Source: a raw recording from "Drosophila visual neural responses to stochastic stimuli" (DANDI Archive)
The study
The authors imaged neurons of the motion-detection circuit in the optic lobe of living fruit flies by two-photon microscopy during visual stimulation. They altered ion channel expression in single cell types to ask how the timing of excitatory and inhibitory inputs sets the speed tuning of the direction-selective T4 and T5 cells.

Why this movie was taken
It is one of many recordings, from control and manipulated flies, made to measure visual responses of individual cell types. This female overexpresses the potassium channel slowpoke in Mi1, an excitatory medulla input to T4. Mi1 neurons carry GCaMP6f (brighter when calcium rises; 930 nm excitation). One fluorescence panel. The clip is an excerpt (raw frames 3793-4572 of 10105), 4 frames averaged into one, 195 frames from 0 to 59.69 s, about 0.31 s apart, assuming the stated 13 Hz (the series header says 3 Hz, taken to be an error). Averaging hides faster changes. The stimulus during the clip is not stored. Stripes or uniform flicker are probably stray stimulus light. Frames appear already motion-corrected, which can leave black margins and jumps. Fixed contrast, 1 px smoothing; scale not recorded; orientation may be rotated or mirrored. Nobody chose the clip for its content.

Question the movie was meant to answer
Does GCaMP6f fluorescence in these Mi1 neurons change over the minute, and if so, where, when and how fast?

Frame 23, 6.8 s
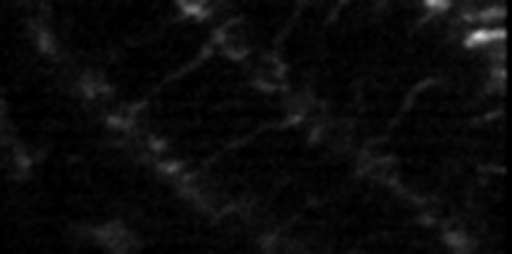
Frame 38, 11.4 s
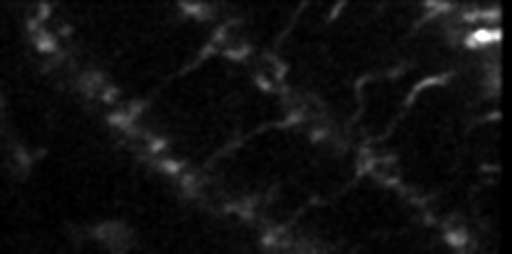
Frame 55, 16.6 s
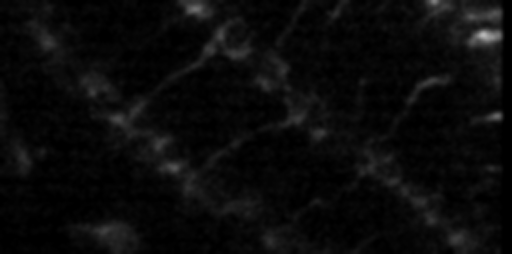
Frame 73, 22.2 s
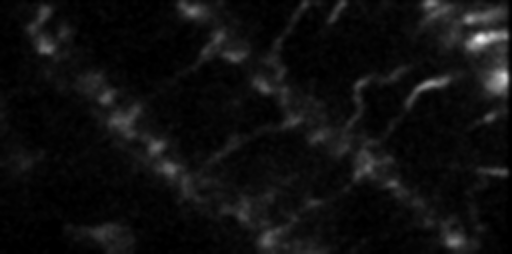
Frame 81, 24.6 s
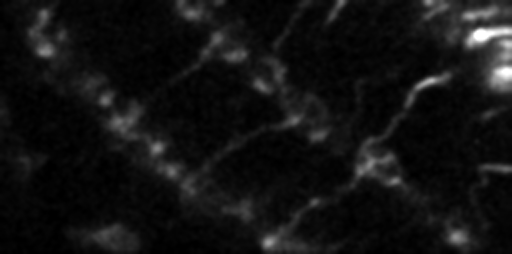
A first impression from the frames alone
Faint horizontal striping seems to appear in the later, falling half of the ten-second cycles and may be an unplanned record of the stimulus. Seen: fine horizontal stripes are discernible in the dark background at times such as 6.8, 8.3, 16.6, 25.8, 28.9, 47.1, 48.9 and 59.7 s. They are hard to see in early-phase frames such as 0.9, 11.4, 22.2 and 31.1 s. The background says such stripes are probably stray stimulus light. Inference: if they are confined to one part of each cycle, the display changes state within the cycle, near the time Mi1 fluorescence begins to fall. That would supply the missing stimulus timing and separate visual drive from spontaneous brain movement. Caution: brighter tissue could mask weak stripes, so visibility by eye is not proof of absence.

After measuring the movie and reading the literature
Stray screen light reveals the hidden stimulus timetable
Faint stripes in the dark parts of all six fly-brain movies examined come and go every five seconds, most likely because light from the display leaks into the microscope, and they show when the display was steady and when it was changing.

One prediction of the favoured reading failed: a steady 180 Hz light should advance by a constant stripe phase between frames, and in six of six movies it did not, even after row-motion correction in the two tried. Irregular frame timing could cause this, but the raw frames, stimulus log and paper Methods were not available. The exact flicker mechanism is therefore untested.

The observation itself holds. In cell-free pixels, stripes of 18.3-pixel period appear along the row axis, with nothing across columns. They alternate 5 s on and 5 s off in six of six movies. Within each movie every striped half-cycle exceeds every stripe-free one, 35 against 34 in all. A schedule fitted before 30 s predicts the rest with AUC 0.78-0.94. Single frames do overlap. Bright tissue is not hiding stripes: injected ones are detected in 79-100% of tested frames.

The background shows which half is which. It fluctuates more when stripe-free in six of six movies, by 2.6-3.8 times after removing its correlation with cell fluorescence. One movie ends in a steady bright and a steady dark spell, both nearly stripe-free, with the striped level at 43-47% of that range. So the stripes most likely mark a steady, mid-level screen, and their absence a changing stimulus. A grey made by rapid switching of a projector is plausible but inferred.

Could processing have made this? Four-frame averaging strongly scales such stripes (gain 0.04-0.95 for frame rates of 12.9-13.1 Hz) and can vary their strength, but does not predict an exact half-duty cycle in six movies with matching background changes. The excerpt holds only six cycles per movie.

With this clock the Mi1 cycle looks visually driven. In the five control and slowpoke movies, background-subtracted fluorescence rises at 26 of 27 stripe offsets and falls at 28 of 29 onsets; control times gave 10 of 28 and 15 of 27 rises. This is timing, not proof of cause. The single nAChR-RNAi movie runs against the pattern, rising at 5 of 5 onsets; genotype and stimulus cannot be separated there.

The nearest paper opened, PMC7515906, treats leaked stimulus light as an artefact to be filtered out, and the dataset record already suspects stray light. What remains is a timetable for six archived clips: a real and useful instrument artefact, not new biology.

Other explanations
1. Mains pickup (180 Hz is 3 x 60 Hz) or detector/scan noise. For: frequency, irregular phase. Against: 5 s gating in 6 of 6 and co-variation with background steadiness in 6 of 6. About 4%.
2. Artefact of four-frame averaging. For: averaging would keep 0.95 of a steady 180 Hz line at 12.9 Hz but 0.50 at 13.0 and 0.04 at 13.1 (calculation), so it strongly scales the amplitude, and a drifting rate could fade stripes. Against: an exact 50% duty at 10 s in 6 of 6, with background flicker changing at the same times, would not follow from drift. About 3%.
3. Masking by bright tissue. Against: cell-free mask, matched brightness, injection. <1%.
4. The striped half is the stimulus and the other half is rest. Against: the background is steadier when striped in 6 of 6 and Mi1 rises at offset in 26 of 27 non-RNAi transitions. For: the RNAi movie rises most at onset (5 of 5). About 10%.
5. Mi1 cycling is contamination by stray light. Against: survives background subtraction; mean background differs little between halves in five of six movies, the exception being control 838 (126 vs 153), where background tracks fluorescence (r 0.87). About 4%.
6. Spontaneous activity or brain movement drives the ten-second cycle. Against: locked to the light schedule in each movie. About 3%; faster fluctuations untested.
7. True rate 3 Hz. Stripes would be about 42 Hz and cycles about 43 s; round 180 Hz and 10 s favour 13 Hz (inference).

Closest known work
Nearest opened: PMC7515906 (passages). Fly two-photon imaging; stimulus light in the detection range produces an image artefact, so filters are used. Same: leaked stimulus light in fly imaging. Differs: the passages do not use the leak as a clock.
- PMC9041195 (passages): stimulus crosstalk makes light artefacts; solved by line-synchronised interleaving. Same class; LEDs, zebrafish and fly larva.
- PMC11025907 (passages): fly projector with 60 Hz refresh, 240 Hz flicker. Same: flicker far above frame rate. Differs: no leak read from images.
- PMC10082110 (passages): DLP projectors; the passage returned does not test the grey-modulation idea.
- PMC8371135 (passages): 2 s flashes on a 4 s intermediate background in Tm9; an ordinary design.
- PMC9474608: could not be opened.
Left as new: only the measured 5 s on/5 s off timetable of these six clips. No opened passage recovers a missing schedule from stripes, but the search was small.

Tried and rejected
- First demodulation script returned nothing; rerun with row profiles.
- Otsu thresholding gave ragged bouts with false breaks; replaced by square-wave fit, then by a held-out test.
- Steady-phase prediction failed, with and without row-motion correction.
- Midpoint claim weakened: 47% of range in the whole mask, 43% in the darkest pixels, one movie only.
- Withdrawn: the earlier count of five subject ids (not recorded), and the claim that 113 cycles is an enlargement alias (127 minus 13.9 fits, but not tested).
- Transition exceptions: one of 27 offsets fell (control 838, -0.28); one of 29 onsets rose (main, +0.31).
- Paper not open; last search refused. Raw 13 Hz frames and the other 9,325 raw frames not supplied.

